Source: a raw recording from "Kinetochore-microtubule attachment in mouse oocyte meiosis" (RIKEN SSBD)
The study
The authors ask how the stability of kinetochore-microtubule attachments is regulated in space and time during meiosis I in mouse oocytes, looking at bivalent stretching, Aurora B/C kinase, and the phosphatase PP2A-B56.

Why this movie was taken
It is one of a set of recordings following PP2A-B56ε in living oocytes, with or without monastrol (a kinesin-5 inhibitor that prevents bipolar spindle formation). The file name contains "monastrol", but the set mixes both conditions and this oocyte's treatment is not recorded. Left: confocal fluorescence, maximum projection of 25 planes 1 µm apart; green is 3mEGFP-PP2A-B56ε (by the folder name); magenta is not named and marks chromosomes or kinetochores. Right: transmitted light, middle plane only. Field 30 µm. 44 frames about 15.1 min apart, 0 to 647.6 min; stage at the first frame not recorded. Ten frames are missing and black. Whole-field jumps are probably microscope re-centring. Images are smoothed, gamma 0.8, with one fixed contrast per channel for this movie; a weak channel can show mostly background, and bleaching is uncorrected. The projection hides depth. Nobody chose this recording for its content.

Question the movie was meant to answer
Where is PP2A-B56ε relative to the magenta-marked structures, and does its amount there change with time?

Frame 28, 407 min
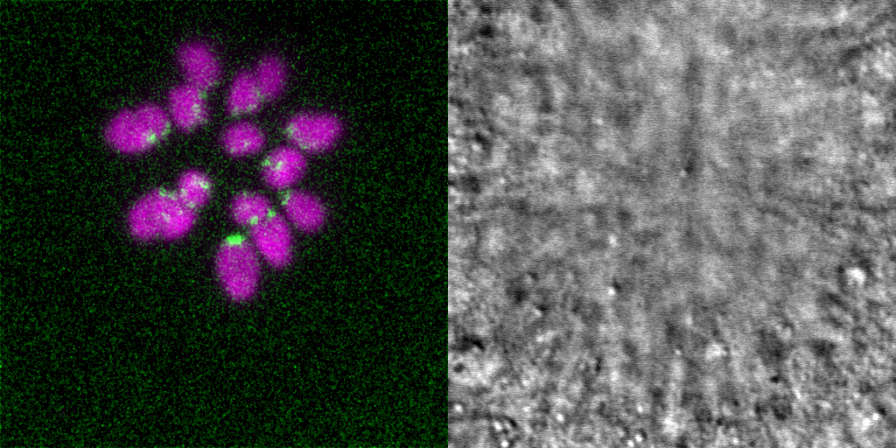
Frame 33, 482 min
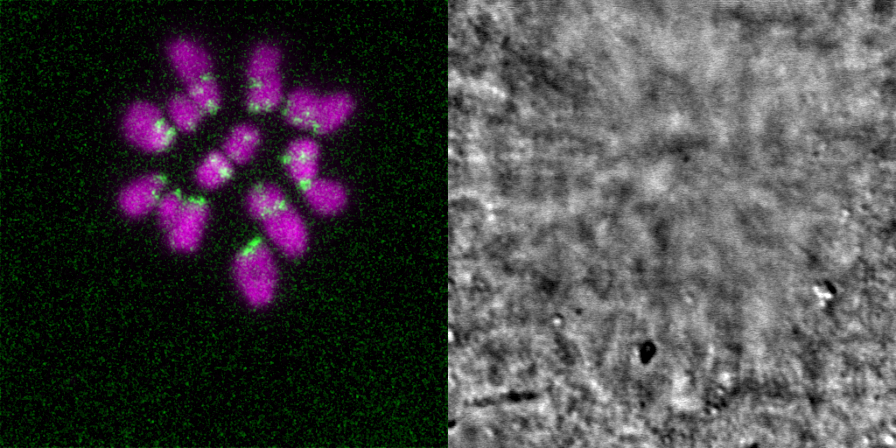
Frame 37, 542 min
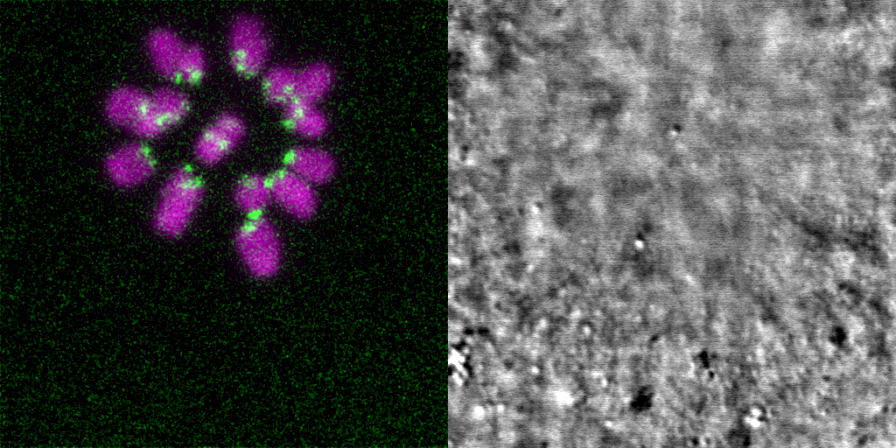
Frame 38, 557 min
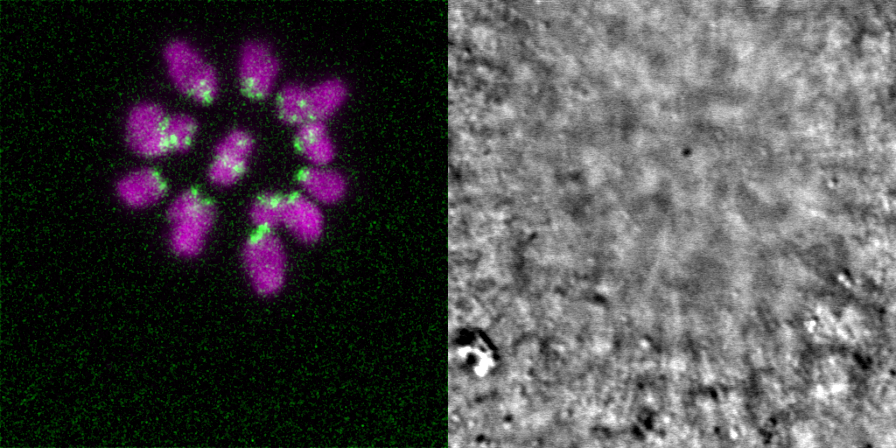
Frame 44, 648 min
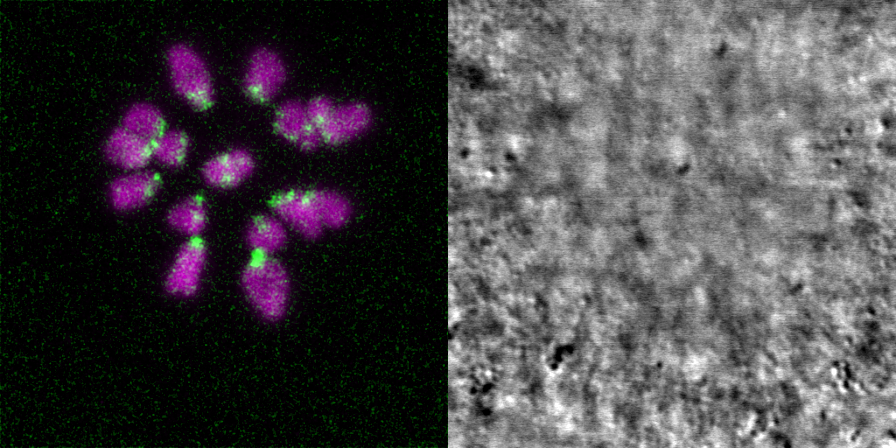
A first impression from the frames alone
PP2A-B56ε lies almost only at pole-facing ends; outer ends stay dark for hours. Seen: from 407 to 648 min nearly every clearly isolated bivalent carries spots, pairs or a bar at its inward end, and no comparable signal at its outer end. Known: mouse centromeres are near chromosome ends, so an extended bivalent with a distal crossover would have homologous centromeres at opposite ends. Inference: either both homologues have co-oriented toward one pole with arms folded outward, or outward kinetochores exist but recruit much less phosphatase. The second option would mean recruitment is sensitive to attachment or position without biorientation. Another oocyte of the set showed inward spots before becoming bipolar, so the pattern does not prove a monopole.

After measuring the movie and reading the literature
Phosphatase spots sit on centre-facing chromosome ends
In one mouse egg whose chromosomes stay in a rosette, phosphatase spots sit at the centre-facing end of the chromosome pairs that can be judged separately, most likely because both partners' attachment sites face the centre, although no marker of those sites was imaged.

First, what could not be tested. Whether outward kinetochores exist needs a constitutive kinetochore marker and the unprojected stack; whether a monopole exists needs tubulin. None is available, and this oocyte's drug treatment is not recorded.

Seen: in L18 the brightest B56e signal was at the inner third in 69 of 70 isolated body-frames from 407 to 648 min, with outer peaks about a fifth of inner ones. These come from one oocyte, 3-8 isolated bodies per frame of 20 expected bivalents; with less smoothing two of 70 reached parity. The same code finds near-equal ends in bipolar oocytes (0.77-1.01). Projection, bleaching, drift and contrast cannot easily make this, because both ends are compared within one body and frame; projection can hide or merge foci, and merged bivalents can mimic pairs. The outer arms are not dark: a diffuse haze of unknown origin grows late, and one version of the focus detector called outer foci on 7 of 9 elongated segments in the last frame, apparently haze.

Cause, inferred: mouse centromeres lie near chromosome ends, so both homologues can face a common centre with arms outward. L1 is the best available test. Its rosette showed inward-only spots (31/33), then bivalents stretched with spots at both ends, while clusters stayed at 27-31 before and 24-36 after. Empty outward kinetochores that filled on biorientation should have raised the number. Early L2 and L4 bivalents also carry paired foci on one face. In L18, inner foci were at least 0.8 um apart in 54/70 body-frames.

Against: the L18 total is threshold-sensitive (27-36 clusters at 0.3, 17-28 at 0.5; L2 gives 31-37 and 25-34), so I no longer rest on a match to 40 centromeres. Eight of 70 body-frames had a single inner focus, five in one angular group. L4 bipolar gives wide pairs too (18/26), so pairing does not discriminate by itself, and L4 totals fall over time. I therefore put geometry at about 85% and sensitivity of recruitment to attachment or position at about 8%.

Prior work: chromosomes on the surface of a microtubule ball before biorientation (PMC3816256) and unstretched bivalents with low kinesin-5 (PMC12457643). The source paper could not be read; its abstract reports kinetochore recruitment independent of stretching, consistent with spots brightening here on compact bivalents. What is left as new is small: an inner/outer B56e ratio in one persistently unstretched oocyte, most simply a view of kinetochore position.

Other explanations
(a) Outward kinetochores exist but recruit little B56e (about 7%). Predicts about 20 inner clusters and a rise towards double at bipolarisation. L18 totals at 0.5 (17-28) would fit; L1, with no rise (27-31 to 24-36) in one oocyte, speaks against it; the single-focus body in L18 is the best candidate and is not excluded. (b) Mixed case: most bivalents inward-paired, a few with one unseen outward homologue (about 5%); overlap prevents a per-bivalent test. (c) Projection, bleed-through or stack-depth artefact (about 3%): the haze may be one, but the focus asymmetry is measured within one body and frame and the same code finds both ends in bipolar oocytes.

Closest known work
Nearest opened: PMC3816256 (passages): mouse oocytes; chromosomes on the surface of a microtubule ball, then a belt, then biorientation. Same: explains a rosette before stretching. Differs: no B56e inner/outer measurement in the passages read. PMC12457643 (passages): Kif11-haploinsufficient and monastrol-treated mouse oocytes, 40 kinetochore positions mapped, outer bivalents fail to stretch. Same: unstretched bivalents with less kinesin-5. Differs: no B56e. PMC12357305 (passages): review, B56 at inner centromere and outer kinetochore in mouse prometaphase I. PMC7363986 (passages): summarises the source's CDK1-BubR1-PP2A step. PMC3898714, PMC8629431, PMC3220673 (opened by word search only): nothing useful on monopolar spindles. PMC6398977 (not opened): B56 isoforms in mitosis. Left as new: only the B56e inner/outer ratio in a persistently unstretched rosette.

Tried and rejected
Absolute 5 sd spot threshold: late outer spots were haze against a falling background; replaced by relative thresholds. Late relative-threshold totals (48-66 foci) are haze-inflated and not used. In a check's elongated-segment version some late L18 segments did have an outer focus (4 of 8 at frame 42, 7 of 9 at frame 44), which the overlay places on the haze; this is a reading, not a test. Foci totals were first taken as support by matching 40 centromeres; the threshold scan shows that match is not robust, so I withdraw it as proof. 'At least 80% with two foci' was also weakened, because L4 bipolar gives 0.73. Per-bivalent kinetochore counts were not possible (11-14 bodies, not 20).

